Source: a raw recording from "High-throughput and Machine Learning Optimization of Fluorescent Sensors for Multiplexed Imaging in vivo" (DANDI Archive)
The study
A project to optimize genetically encoded fluorescent sensors, asking how well they report neuronal activity in vivo. Neurons in primary visual cortex of living mice expressed one green or red calcium indicator; several fields and depths per mouse were filmed by two-photon microscopy, during spontaneous activity (green sensors) or drifting gratings (red sensors).

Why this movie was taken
It is one recording of that collection, not chosen for its content: mouse C3 (P90, sex unknown), site 3, field 3, depth not given. Neurons express jRCaMP1b, a red indicator that brightens as calcium rises with firing (1100 nm excitation). Left: fluorescence in gray, fixed contrast. Right: dF/F of the same field against each pixel's 25th percentile in this clip, linear from -3.1% (black) to +15.8% (white), so zero is dark gray; fine flickering grain is noise. Gratings were shown, but their times and directions are not in the file. The clip covers 0 to 59.6 s: 150 frames, 0.4 s apart, each averaging 12 raw frames (30 Hz), from mid-recording. The right panel is also smoothed in space and over 3 frames, blurring brief or small events. No motion or bleaching correction; scale not recorded; orientation may be rotated or mirrored.

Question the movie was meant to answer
Does jRCaMP1b fluorescence change in this field during grating stimulation, and if so where, when and by how much?

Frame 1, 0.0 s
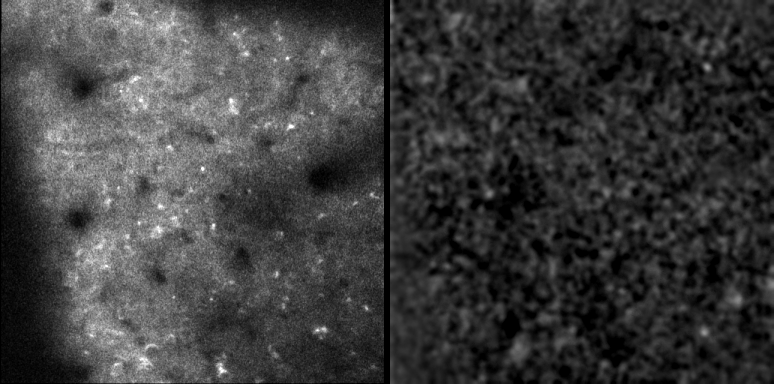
The field is living primary visual cortex, where neurons expressing jRCaMP1b pack their cell bodies among a dense neuropil of dendrites and axons. When a neuron fires, voltage-gated channels admit calcium. It binds the sensor's calmodulin domain and brightens its red fluorophore, then fluorescence falls as calcium is pumped out and the sensor unbinds; in other V1 work it halved about 0.5 s after a grating ended [PMC4846379]. V1 neurons normally prefer particular grating orientations and directions, so drifting gratings should recruit different subsets in turn, along with the summed input and output of the neuropil.

The labelled neuropil forms a nearly continuous glow that almost hides the cell bodies: many are dim rings, as expected when the sensor fills cytoplasm but not the nucleus. So many somata suggest a cell layer, probably layer 2/3, rather than a cell-free superficial plane. The large dark holes are probably blood vessels cut across, and the broader dark margins may be shadows of overlying vessels. Bright puncta could be boutons, dendritic pieces, sensor-filled cell parts or pigment, so brightness alone does not indicate activity. Lysosomal sensor deposits are less likely, since they were found with jRGECO1a but not jRCaMP1a/b [PMC4846379].

The tissue now sits near its low-calcium reference: dF/F is mostly grain around zero, and the few slightly raised spots cannot yet be told from noise. No coordinated response is visible, and whether a grating is on is unknown.

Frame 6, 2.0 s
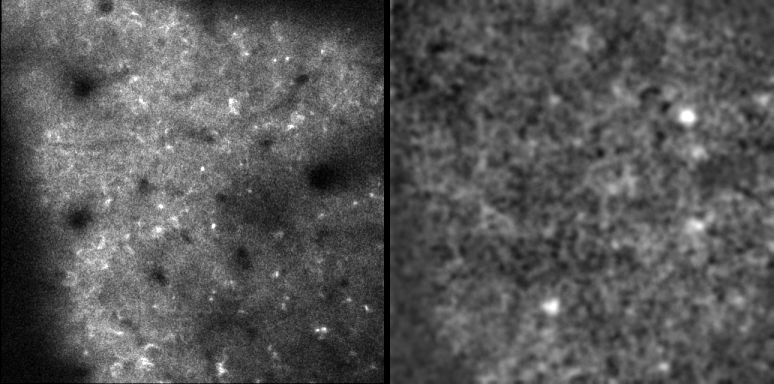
Calcium is rising across nearly all of the labelled neuropil, as many dendrites and axons become active together: dF/F climbs from about zero to 3.4%, and the tissue around the large vessel rises with the rest. A grating is the likely drive. In published V1 work with this sensor, 4 s of blank screen alternated with 4 s of grating [PMC4846379], and other recordings from this mouse brighten on that 8 s cycle when timed from their own start. On the same cycle a grating would come on here at about 1 s. The climb has begun by 0.8 s, which smoothing across frames and some spontaneous activity could explain. The cortex stays steady, so movement is an unlikely cause.

On top of this rise, small sites light up one after another. One of the faint spots in the first frame was probably a real transient on a bright punctum: it reaches 14% at 0.8-1.2 s and sinks to 9% by 2.0 s. It starts before the expected grating, so spontaneous firing is likelier there. A second site rises from 1.2 s and exceeds 15% by 2.0 s. A third, near the large vessel, does the same; it is a ring-shaped cell body whose whole disc brightens while the bright punctum beside it stays put, so a neuron's firing explains it better than a structure moving into the plane.

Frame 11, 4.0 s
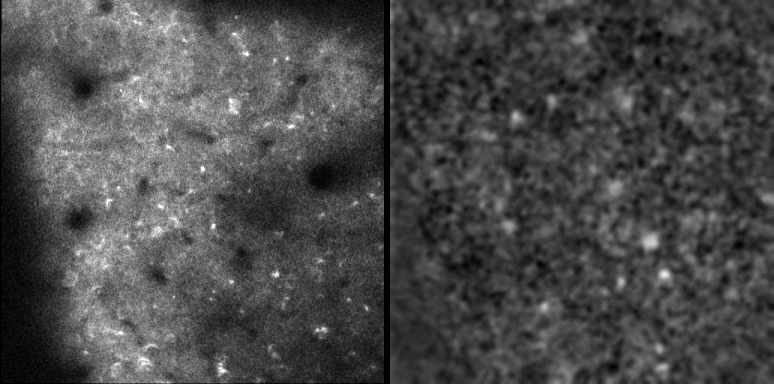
The neuropil response relaxes but does not end: dF/F drops from 3.4% to 1.5% by 3.2 s, then holds near 1.5% through 4.0 s. A strong start followed by a weaker sustained phase suits cortex adapting while its drive continues, and on the 8 s cycle a grating would still be on. Calcium pumping and sensor unbinding limit how fast the early part can fall.

The strongest local sites follow a similar course. The cell body near the large vessel drops from 15% at 2.4 s to 9% at 2.8 s and 5% at 3.2 s, but stays a little above the neuropil at 4.0 s. The other early site falls from 11% at 2.4 s into the background by 4.0 s. Known jRCaMP1b decay, a halving in about 0.5 s [PMC4846379], allows this.

Meanwhile a different site, about as wide as a cell body, emerges at 2.4 s and holds near 12% from 3.2 to 4.0 s, perhaps a neuron firing repeatedly as the surrounding neuropil quiets. Two smaller spots strengthen to 9-13% by 4.0 s on bright puncta. The tissue shows no detectable shift, so calcium entering those compartments is the likelier cause, although a tiny local movement of a bright punctum is hard to exclude.

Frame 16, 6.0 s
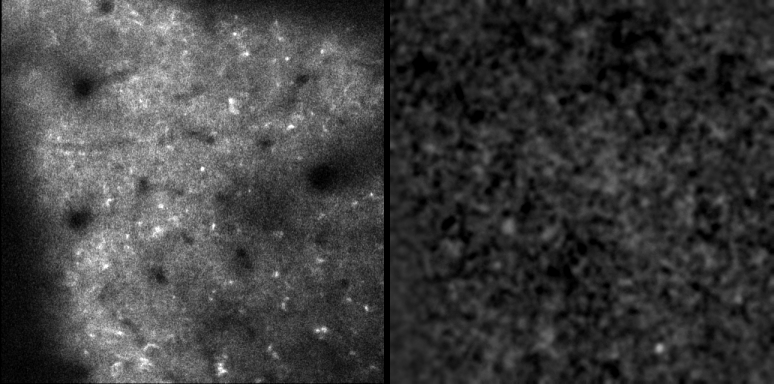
The network returns to a low-calcium state: the sustained neuropil signal, still 1.6% at 4.4 s, drops to 0.4% at 5.2 s and slightly below zero by 6.0 s. This fall comes when the grating would end on the 8 s cycle, about 5 s, so loss of visual drive is the likely cause, with calcium extrusion and sensor unbinding setting the decay.

The active sites switch off within about a second of each other, with some spread. The soma-sized site dims first, to 7% at 4.8 s and 2% at 5.2 s, nearly three seconds after it appeared. Two neighbouring sites in another part of the field are brightest at about 4.8 s; one is down to 4% by 5.6 s and the other to 2% by 6.0 s. Such staggering fits separate neurons or dendrites ending their firing at slightly different moments.

The brightest site, on a punctum, exceeds 15% at 4.4-4.8 s and fades to 4% by 5.6 s. Its compact flare is probably a genuine transient in a bouton, dendrite or small cell part, since the surrounding tissue does not move. One weak site persists, near 8% at 6.0 s.

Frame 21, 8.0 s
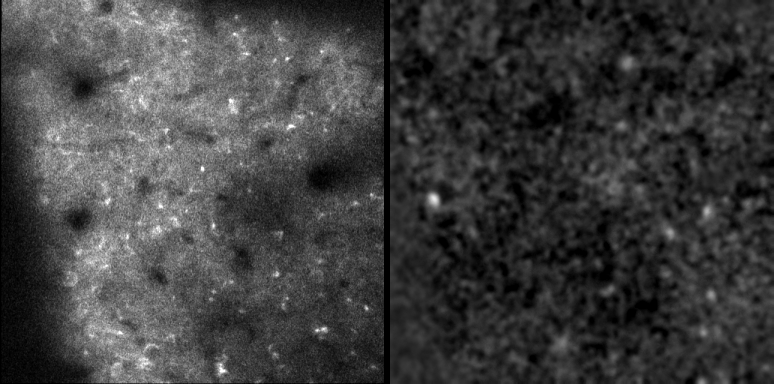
Rather than a shared rise, calcium probably now increases in separate patches and small compartments. On the 8 s cycle the screen would be blank, so this looks like spontaneous rather than grating-driven activity. Most neuropil stays slightly below zero dF/F, but a diffuse patch in the shaded tissue beside the large vessel stands at 3-4% at 6.4-7.2 s and weakens by 8.0 s. Its breadth suggests many dendrites and axons with common input, though a change in blood absorption in the overlying vessel could contribute.

As the last compact site fades by 6.8 s, new ones switch on. The strongest, at the tissue margin near a smaller vessel, appears at 7.2 s and reaches about 13% at 8.0 s, perhaps a dendrite or bouton in an active neuron. Two weaker sites below the large vessel strengthen to 7-9% by 8.0 s. A fainter, broader site elsewhere builds from 6.8 s to 5-6%, on a cell-body outline, so a single neuron is probably becoming active. This scattered recruitment suits neurons firing independently while no shared stimulus drives them.

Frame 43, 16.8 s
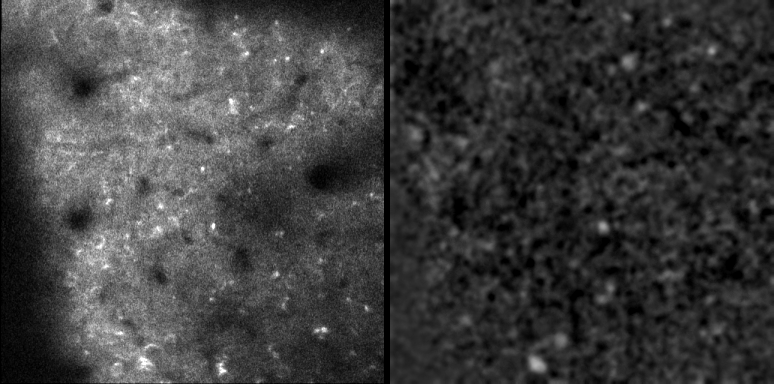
The labelled neuropil passes through a second shared bout with the same shape as the first. Its dF/F rises from below zero at 9.2 s to 1.4% at 9.6 s and a 3.1% peak at 10.4 s, holds near 1.5% until 12.8 s, then falls below zero by 14.0 s. The peak comes 8.4 s after the first, and the onset, sustained phase and fall fit a grating lasting from about 9 to 13 s on the 8 s cycle, rather than a random bout. A diffuse patch near the tissue margin is raised further at the peak, suggesting uneven drive.

The faint, broad site noted at 7.6 s becomes a strong response. It exceeds 15% from 10.0 s, is still 12% at 13.2 s and is down to 4% at 14.0 s. It is a cell body that brightens across its width, so a neuron firing throughout the stimulus is the likely source, although its activity began before the grating would have come on.

Other sites below the large vessel flare more briefly; one reaches 14% at 10.8 s. The tissue then dips to about -1% at 14.8 s. A small shared rise to 0.9% follows at 16.0 s, when the screen should be blank, and the main cell body and a few other sites reappear at 7-12%, still fading at 16.8 s. This looks like a brief spontaneous event.

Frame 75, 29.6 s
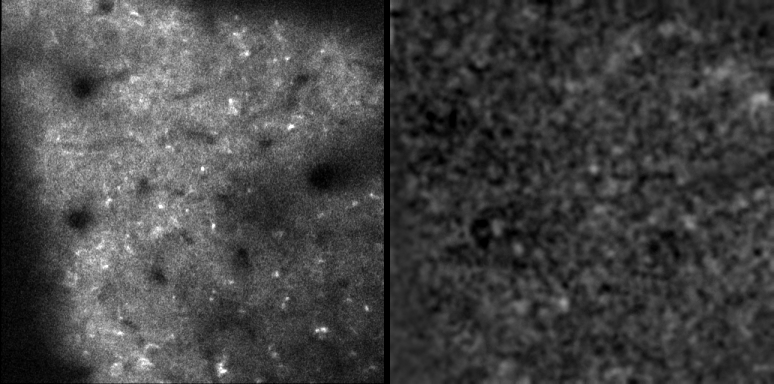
The labelled neuropil goes through two shared calcium bouts, the second the strongest so far. The first climbs from 0.2% at 17.2 s to 3.5% at 18.4 s, relaxes to about 1.4% at 20.4-20.8 s and is below zero by 22.8 s. The second reaches 6.7% at 26.4 s, falls to 1.8% at 28.8 s and 0.7% at 29.6 s. Peaks near 2, 10.4, 18.4 and 26.4 s are evenly spaced by about 8 s, as repeated gratings would produce. A separate hump of about 2.5% at 24.4-24.8 s precedes the expected onset at 25 s, so spontaneous activity probably adds to the large second bout.

Local sites join at different times. One on a bright punctum beside the large vessel exceeds 15% at 18.8-20.0 s. In the second bout the cell body above the large vessel is at 15% or more from 25.6 to 26.8 s and still 10% at 27.6 s. A site below the vessel and another toward the lower field hold 12-15% or more from about 26 to 28.8 s, then fade as a 25-29 s grating would end. A cell body toward the field's centre reaches 10%. Two small spots flare to 15% only at 28.4-28.8 s. This mix of early, sustained and late responses suits neurons with different inputs. At 29.6 s several sites are still fading at 6-8%.

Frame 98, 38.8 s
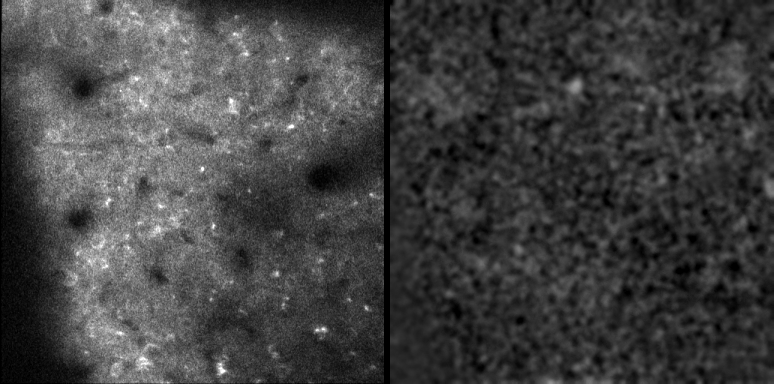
Another bout of shared activity sweeps the labelled neuropil. Its dF/F bottoms at -1.1% at 30.8 s, recovers to 1.3% by 32.8 s, reaches 5.4% at 34.4 s, falls to 3.1% at 35.6 s and lingers at 1.2% at 37.2 s before settling near 0.5% at 38.8 s. The early part is uneven: at 32.8 s the tissue above the large vessel is at 1.6% and a patch at the tissue margin near 3%, while the tissue below the vessel is still slightly negative. That head start precedes a grating expected at 33 s and is probably spontaneous. The earlier dip could, as a guess, reflect extra blood absorbing light after the previous bout.

Local calcium follows its own timing. Two sites brighten to 12-14% by 32.8 s, before the main rise. The cell body above the large vessel peaks at 15% at 34.4 s and is back to background by 36.0 s, whereas a ring-shaped cell body in the shaded tissue toward the large vessel stays at 14% or more from 34.4 to 36.4 s and drops to 5% at 37.2 s. Another site holds 13-16% in the same place from 34.4 to 36.8 s and is down to 3% at 38.0 s. Brief and sustained responses to one stimulus would differ in this way, and both sustained sites fade as a 33-37 s grating would end. Only faint spots remain at 38.8 s.

The peak comes 8.0 s after the last, extending the regular rhythm and making repeated gratings the likeliest cause.

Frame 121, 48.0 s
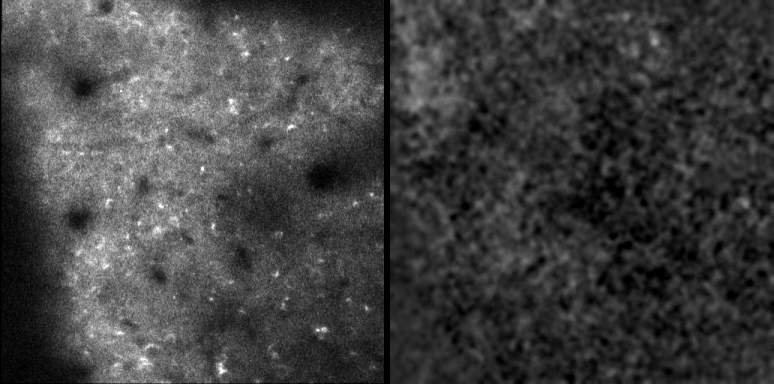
The labelled neuropil passes through another shared calcium bout. Its dF/F is slightly below zero at 40.4 s, peaks at 4.9% at 42.0 s and falls to 2.1% at 43.6 s. It then rises again to 2.8% at 44.8 s, most at the tissue margin, near 5%, and about 3% in the field above the large vessel, while the centre and the side below the vessel stay near 2%. This second rise starts at 44.0 s, before a 41-45 s grating would end, so it is not an offset response; locally different drive or spontaneous activity could produce it. By 46.4 s the shared signal is gone, and it dips to -0.5% at 46.8-47.2 s.

One site at the field's edge is already at 14% at 40.4 s and fades by 42.8 s, so it starts before the grating. The cell body in the lower field that responded at 10-13 s switches on again: 9% at 42.0 s, above 15% at 42.8-43.2 s, 10% at 44.8 s and 2% at 46.4 s. Its two strong responses lie four cycles, 32 s, apart and it stays near background during the gratings expected between. If the eight directions follow in order, four steps would reverse direction while keeping orientation, so this neuron may be orientation tuned. Two small sites near 10% at 46.4 s fall in the blank period. At 48.0 s a diffuse patch near the tissue margin is still raised to about 3%.

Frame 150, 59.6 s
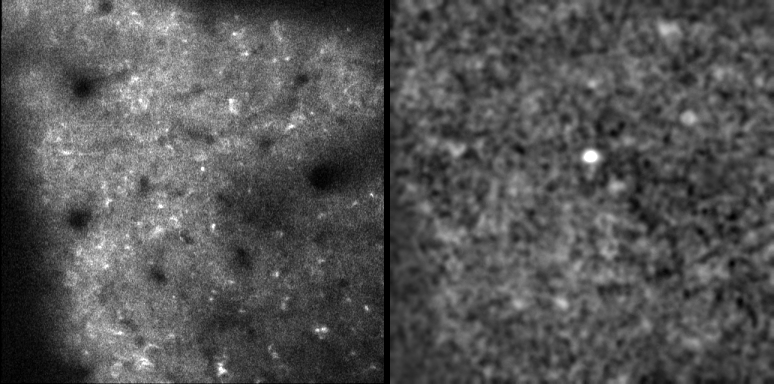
Two more bouts of shared activity cross the labelled neuropil. The first peaks at 2.9% at 50.4 s, slightly stronger below the large vessel, stays near 2% through 52.4 s and drains to 0.3% at 53.6 s. A small rise to 1.7% at 54.8 s falls in the expected blank period, so it is probably spontaneous. After a slight dip at 56.8 s the second bout climbs to 3.5% at 57.6 s and 5.3% at 58.0 s, and is still 3.2% at 59.6 s.

Local calcium again keeps its own timing. A site beside the large vessel exceeds 14% only between bouts, at 54.8-55.6 s. A ring-shaped cell body above the vessel reaches 15% at 48.8 s, is quiet through the weak bout, then exceeds 15% at 57.6-58.0 s and drops to 9% by 58.8 s. Its neighbour, the repeatedly active cell body, stays above 15% from 57.2 to 58.8 s and is still 10% at 59.6 s.

A cell body toward the field's centre reaches 10% at 58.0 s and passes 15% from 58.8 s as the neuropil falls. It and a site in the lower field, now at 11%, were also active at 26-29 s, four cycles earlier, which would suit tuning to one orientation. The 50.4 and 58.0 s peaks keep the 8 s rhythm, so repeated gratings remain the likeliest cause, though the stimulus times are not given.

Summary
In this living visual cortex, jRCaMP1b turns calcium entry during firing into brighter fluorescence, which fades as calcium is cleared and the sensor unbinds. The labelled neuropil rose in eight shared bouts, peaking near 2.0, 10.4, 18.4, 26.4, 34.4, 42.0, 50.4 and 58.0 s at about 3-7%. Most bouts began sharply, relaxed to a weaker phase and drained after about 4 s, as adapting responses to a lasting stimulus would. Smaller rises, near 16, 24.4 and 54.8 s, fell outside this rhythm and are probably spontaneous.

The plane contains many ring-shaped cell bodies, and several of the strongest compact sites are such somata. They kept their own schedules: some brief, some sustained, some active only between bouts. Others lit compact puncta. The tissue showed no measurable lateral movement, so movement is a weak explanation for these events, though a small axial shift of a single punctum cannot be excluded.

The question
The movie answers partly. Fluorescence changes across almost the whole labelled field: neuropil by about 3-7% in every bout, and cell bodies or puncta by 15% or more, including one soma above the large vessel near 2, 26, 34 and 58 s and one in the lower field near 10-13 and 43 s. The change scales with how brightly each region is labelled, so light leaking from the screen could explain little of it. The 8 s rhythm matches the published protocol for this sensor, 4 s blank then 4 s grating in eight directions [PMC4846379], and four recordings of this mouse, begun at different points, all rise about 4 s into each 8 s cycle counted from the start of recording. Gratings are therefore very probably the cause, on from about 1, 9, 17 s and so on. Neuropil responses to gratings are known in mouse V1 [PMC5519560]. Actual stimulus times and directions are still missing, smoothing blurs onsets, and the display clips responses near 16%.

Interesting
1. Response patterns repeat every fourth bout. Across the field, the spatial pattern of local responses is most alike between bouts 32 s apart, here (correlation 0.16 against about 0.06 at other spacings) and in the other three jRCaMP1b recordings examined. Single sites show it: the lower-field cell body near 10-13 and 43 s, and the central one near 26 and 59 s. If the eight directions were shown in 45-degree order, these pairs share an orientation with opposite motion, so orientation tuning is likely. Confidence is moderate, because each direction appears only once here and the order is unknown. The full recording, sorted by direction, would test it.

2. Some activity is not set by the gratings. Cells or puncta peak in expected blank periods, near 8, 16, 22.4, 48.8 and 55 s, and the neuropil rises before the expected onset near 24.4 and 32.8 s. The late sites at 35.6, 43.2 and 59.6 s, by contrast, and the start of the second neuropil rise at 44.0 s fall within expected gratings, so they are better read as sustained or delayed responses than as offset responses. Confidence is moderate. Varying grating duration and monitoring arousal would separate these.

3. The tissue dips below reference between some bouts, most clearly to about -1% near 14.8 and 30.8 s. In V1, activity-independent GFP also dims when gratings appear, probably through blood absorbing light [PMC12119086], so blood volume could contribute here and would work against the rises. Suppressed firing is an alternative. Confidence is low, since a 25th-percentile reference guarantees some negative values. Simultaneous vessel-diameter imaging and a calcium-insensitive label would help.

